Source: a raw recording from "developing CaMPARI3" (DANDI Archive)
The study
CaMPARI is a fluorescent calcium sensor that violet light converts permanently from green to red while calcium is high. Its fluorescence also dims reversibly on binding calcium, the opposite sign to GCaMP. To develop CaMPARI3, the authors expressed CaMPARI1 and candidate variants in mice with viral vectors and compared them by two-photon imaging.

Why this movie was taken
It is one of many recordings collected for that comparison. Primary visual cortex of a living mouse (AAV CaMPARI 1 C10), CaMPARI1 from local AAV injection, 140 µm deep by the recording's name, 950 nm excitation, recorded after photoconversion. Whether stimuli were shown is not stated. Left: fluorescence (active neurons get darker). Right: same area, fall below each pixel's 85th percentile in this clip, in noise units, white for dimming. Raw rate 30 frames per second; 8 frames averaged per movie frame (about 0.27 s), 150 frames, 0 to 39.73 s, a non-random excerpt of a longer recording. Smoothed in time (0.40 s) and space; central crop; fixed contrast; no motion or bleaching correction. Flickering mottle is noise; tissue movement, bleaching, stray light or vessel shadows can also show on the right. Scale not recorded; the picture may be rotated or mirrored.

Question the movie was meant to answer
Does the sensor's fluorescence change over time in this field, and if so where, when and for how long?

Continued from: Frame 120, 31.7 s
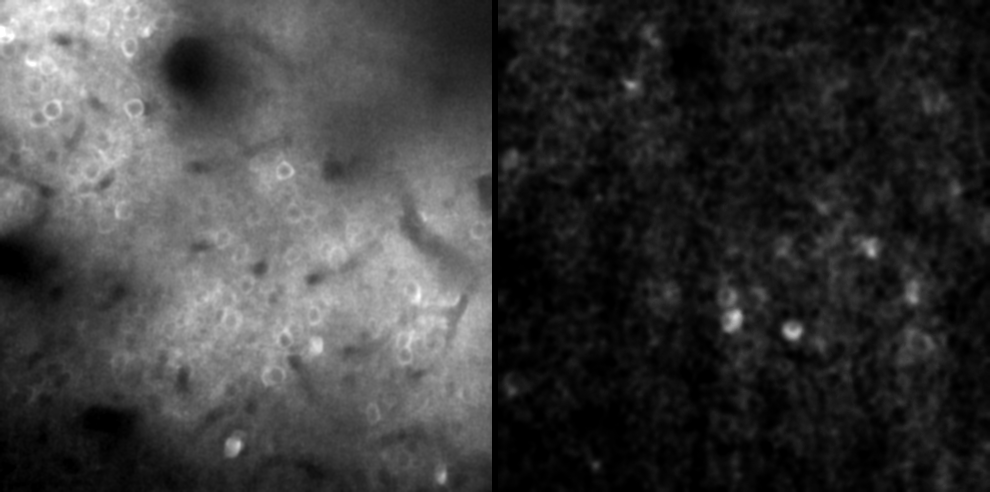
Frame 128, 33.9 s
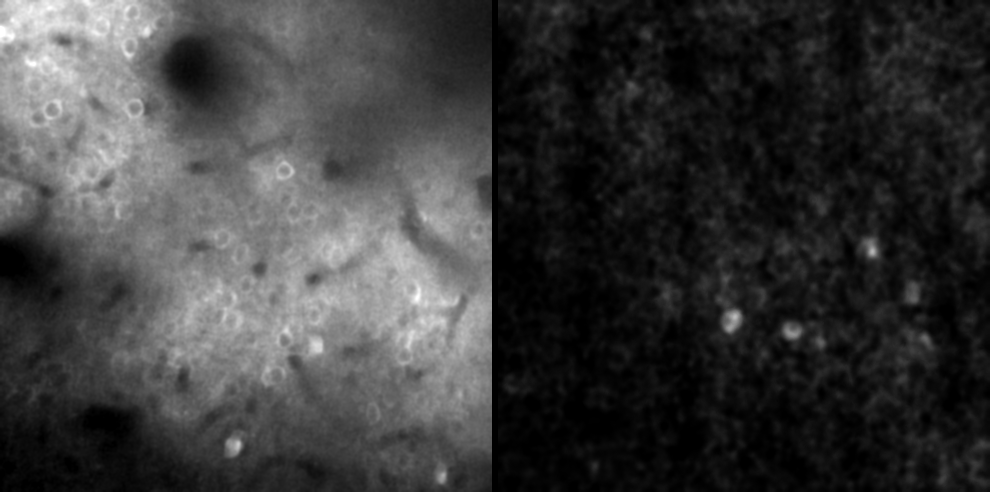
The central pair settle onto a plateau in their third shared high-calcium state. The first neuron eases by 32.5 s and then declines little. The second stays strongly dim until about 33.1 s, then eases as well, leaving a ring around its sensor-poor nucleus. These changes are small, about a tenth of the dimming in each cell, so firing may have slowed a little in the first before the second, but neither is clearing calcium as the pair did after the earlier episodes. The plateau is also shallower than in the second episode.

The neighbouring ring beside the second neuron fades almost completely, as do most weak sites, and the neuropil brightens slightly, which may exaggerate the pair's easing. Against that trend, the spot by the branching vessel strengthens to 32.8–33.1 s, about 12% down, before easing, which makes a weakly labelled active cell or neurite likelier there. The site on the bright process fades as the adjacent small vessel becomes less distinct, again favouring movement. The filled cell shows only a faint edge dimming from 32.5 s, which could be a small shift.

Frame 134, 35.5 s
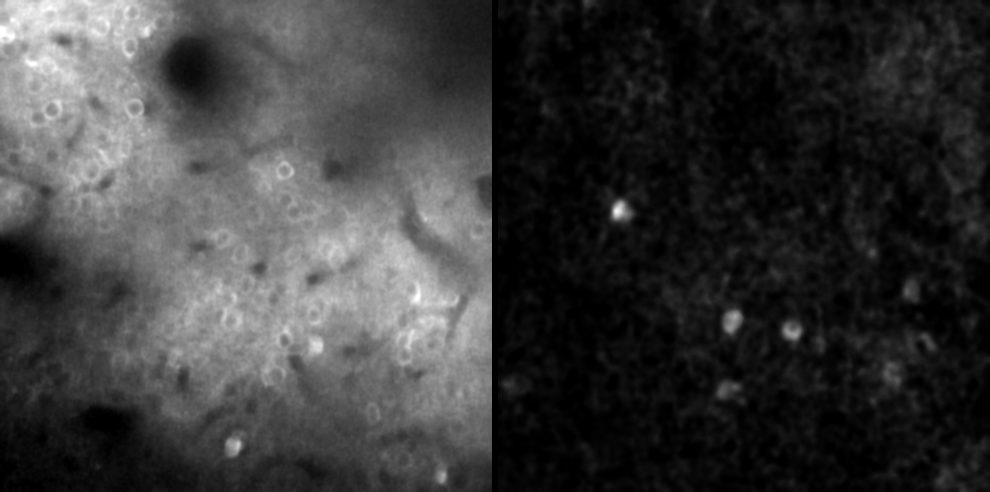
The neuron outside the central cluster that fired at about 15 s enters a high-calcium state again, while the central pair hold part-way. The responding site lies in the soma-rich tissue toward the side vessel, at the same position as that earlier transient. It shows little more than a trace at 33.9 s, dims steeply from 34.4 to 34.9 s and stays near maximal to 35.5 s, again about a fifth down. Neighbouring rings keep their positions, favouring a burst of firing over a shift, and the repeat at one place makes a single neuron likely. Both of its responses begin outside the field-wide neuropil falls, so it probably follows different input from the pair.

Both members of the pair keep much of their dimming around paler nuclear centres. They dim slightly more near 34.9 s and ease slightly by 35.5 s. Earlier recoveries took about three seconds, so continued firing probably offsets clearance.

Two weaker sites appear around 34.7 s, one near the second neuron and one toward the field edge, and may be less active cells. The spot by the branching vessel recovers more than half of its dimming.

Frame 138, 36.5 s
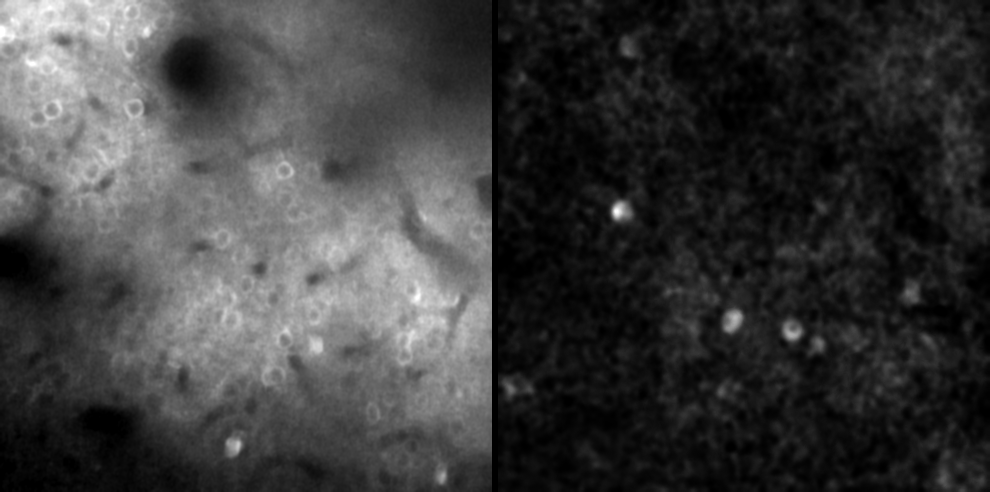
The central pair hold their third high-calcium state without further recovery, and the neuron outside the cluster stays high too. Both members of the pair keep nearly constant dimming to 36.5 s, clearest in the first as a ring around its sensor-poor nucleus. Six seconds or more into this episode, continued firing probably still balances clearance; a slight apparent strengthening is no larger than the rise in surrounding neuropil. The outside neuron remains near maximal, about two seconds after onset, already longer than its earlier transient stayed near its peak, so it is probably firing a longer burst this time.

The filled cell beside the first neuron dims in one part from 36.0 s, probably modest activity or a small shift. A ring-shaped soma near the large round vessel shadow begins to dim faintly. The two sites that appeared around 34.7 s fade instead, even as patchy neuropil dimming spreads a little. Opposite changes argue against one field-wide brightness drift, and this small neuropil change is much weaker than the three field-wide falls before it.

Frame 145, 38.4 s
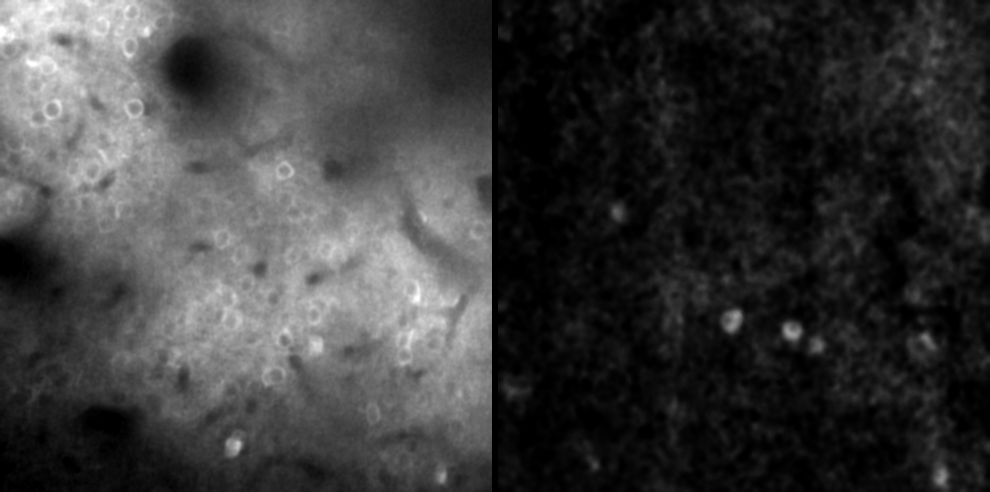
The neuron outside the central cluster clears calcium while the central pair stay high, so the two episodes are ending independently. The outside neuron is still strongly dim at 36.8 s, then weakens steadily from 37.1 s and has lost about half its dimming by 38.4 s. That fits a burst of firing that kept calcium high for about two seconds, then extrusion and sensor release. The pair barely change over the same period, about nine seconds into their third episode. The outside neuron loses half its dimming within two seconds, and the pair did the same after their earlier episodes, so the pair are probably still firing. The first neuron's paler nuclear centre partly fills in.

The filled cell beside it keeps a weak dimming that becomes rounder and soma-sized, making modest activity somewhat likelier than a shift. Another filled cell, at the field edge, dims compactly from 37.3 s, and a weak site appears by a ring soma near the bright process at 37.9 s; either could be activity or local movement. The faint response near the large round vessel shadow ends.

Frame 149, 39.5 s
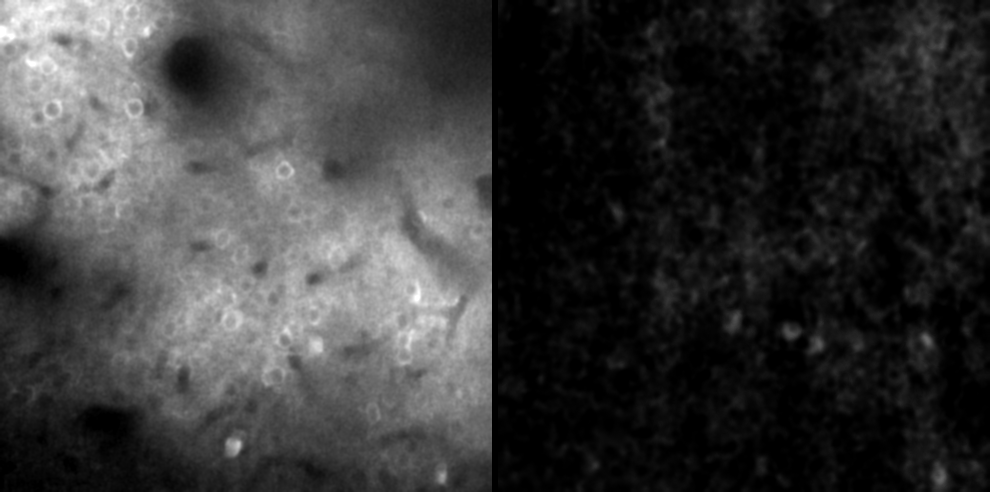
The central pair finally begin to leave their third high-calcium state together, about nine seconds after it began. Dimming in both cells is still clear at 38.7 s, then weakens in every frame to 39.5 s, at a similar rate. The second neuron is left with a faint patch as its bright cytoplasmic rim returns in place, and the first with a crescent of residual dimming. After the long plateau, this parallel decline suggests that shared input has dropped and firing has slowed, letting calcium extrusion and sensor release take over. Roughly half the dimming remains as the clip nears its end, so the full duration cannot be measured.

The outside neuron continues to recover but keeps a small residue, about a quarter of its peak. The filled cell beside the first neuron eases only slightly, so it does not simply follow the pair; weak separate activity or a small shift remains possible. The site by the bright process also persists, with local movement still plausible there, while the filled cell at the field edge partly recovers. The neuropil brightens by about 1%, so part of these weaker changes may be field-wide.

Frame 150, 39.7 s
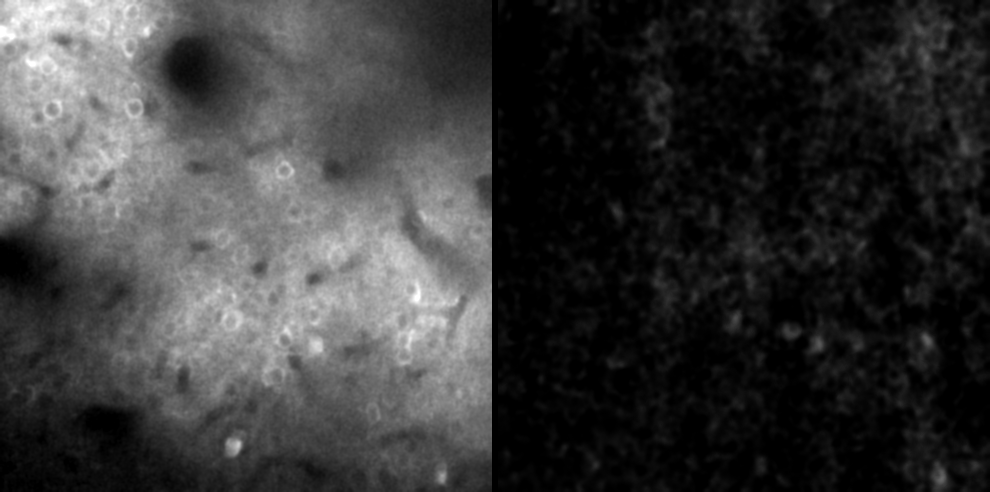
The central pair continue to clear calcium as the clip ends. Dimming weakens a little further in both cells from 39.5 to 39.7 s: the second neuron keeps a faint patch, and the first a fading crescent around its sensor-poor nucleus. Each still has a little under half of its plateau dimming. This small step continues the earlier decline, consistent with extrusion and slow sensor release after firing has slowed. The end of the third episode is not captured.

The filled cell beside the first neuron and the site by the bright process barely change while the pair recover. They do not simply follow the pair, but weak activity and local movement remain unresolved there.

Across the clip, the best-supported activity is the pair's three shared episodes, each lasting several seconds, and the shorter transients in neurons outside the cluster, one of which fired twice. Common input probably links the pair. The neuropil fell three times about twelve seconds apart, and other recordings of this dataset keep the same rhythm from their start, so this input is probably a timed visual stimulus. The record does not confirm one, and some firing began between the falls.

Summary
CaMPARI1 fills the cytoplasm of these visual cortex neurons. Firing lets calcium in, the sensor binds it and dims, and brightness returns as pumps and exchangers clear calcium and the sensor releases it.

Most somata stay near their bright level throughout. Two ring-shaped somata in the central cluster dominate. By position, they also match the two weak soma dimmings at 0.0 s, so the clip probably opens at the tail of an earlier shared episode. Three more follow: about 6 to 13 s, 15 to 25 s (the second neuron joining near 17 s), and from 29.5 s, about half recovered at 39.7 s. The first two recoveries take about three seconds, and long plateaus probably reflect continued firing.

Neuropil across the field dims by 3 to 4% with each episode, falling at about 5.6, 17.6 and 29.3 s. Five other recordings of the dataset dim on the same 12 s cycle, at the same phase from their start. The cycle equals the 4 s grating plus 8 s grey screen used in similar published CaMPARI recordings (PMC9871923), so the episodes are probably visually driven.

One outside neuron fires twice on its own schedule, from 14.4 s and from 34 s, and another dims at 26 to 29.5 s and probably near 3.5 s. Weaker soma-sized responses appear during the shared episodes. The spot by the bright process and the filled cells remain ambiguous because tissue movement could contribute.

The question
Yes for the central pair and for the outside neuron that fires twice. Their fluorescence falls and recovers within soma outlines while neighbours hold their brightness. The frame at 17.3 s shows the first neuron dim and its partner just starting; at 24.8 s both rims are bright again; at 33.9 s both are dim; at 39.7 s both are fading. Relative to surrounding tissue the pair dim by about 18 to 19%, 20 to 24% and 13 to 16% in the three episodes, staying beyond half of that for about 4 to 5, 5 to 6.5 and 9 s. The outside neuron dims by about a fifth, for about two and then four seconds at half depth.

The clip does not settle the spot by the bright process or the filled cells. Without a logged stimulus it cannot prove which responses are evoked, and without other variants it cannot rank CaMPARI1's performance.

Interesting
1. The pair repeatedly activate together, roughly with the 12 s neuropil cycle, yet the first neuron starts about two seconds before the second neuropil fall, and the third episode outlasts what a repeat of the first would predict. Timed visual input plus ongoing activity could explain this. I am confident of the co-activation and of the shared cycle, less so of the stimulus. Logged stimulus times, with locomotion and paired patch recordings, would test it.

2. The pair's high-calcium state persists for many seconds, but once it ends the pair lose half their dimming in one to two seconds, about as fast as the outside neuron. Sustained firing therefore seems likelier than slow sensor release. I am moderately sure. Cell-attached recording during imaging would show when spikes stop.

3. Few somata respond clearly, and the brightly filled cells dim by 10% at most. In superficial layer 2/3 of mouse V1 only around half of neurons respond to gratings (PMC7092962), but heavy expression could also buffer calcium or impair cells, and earlier photoconversion could have reduced green signal in active ones. This is a guess. Comparing each cell's red-to-green ratio and expression level with its dimming would help.

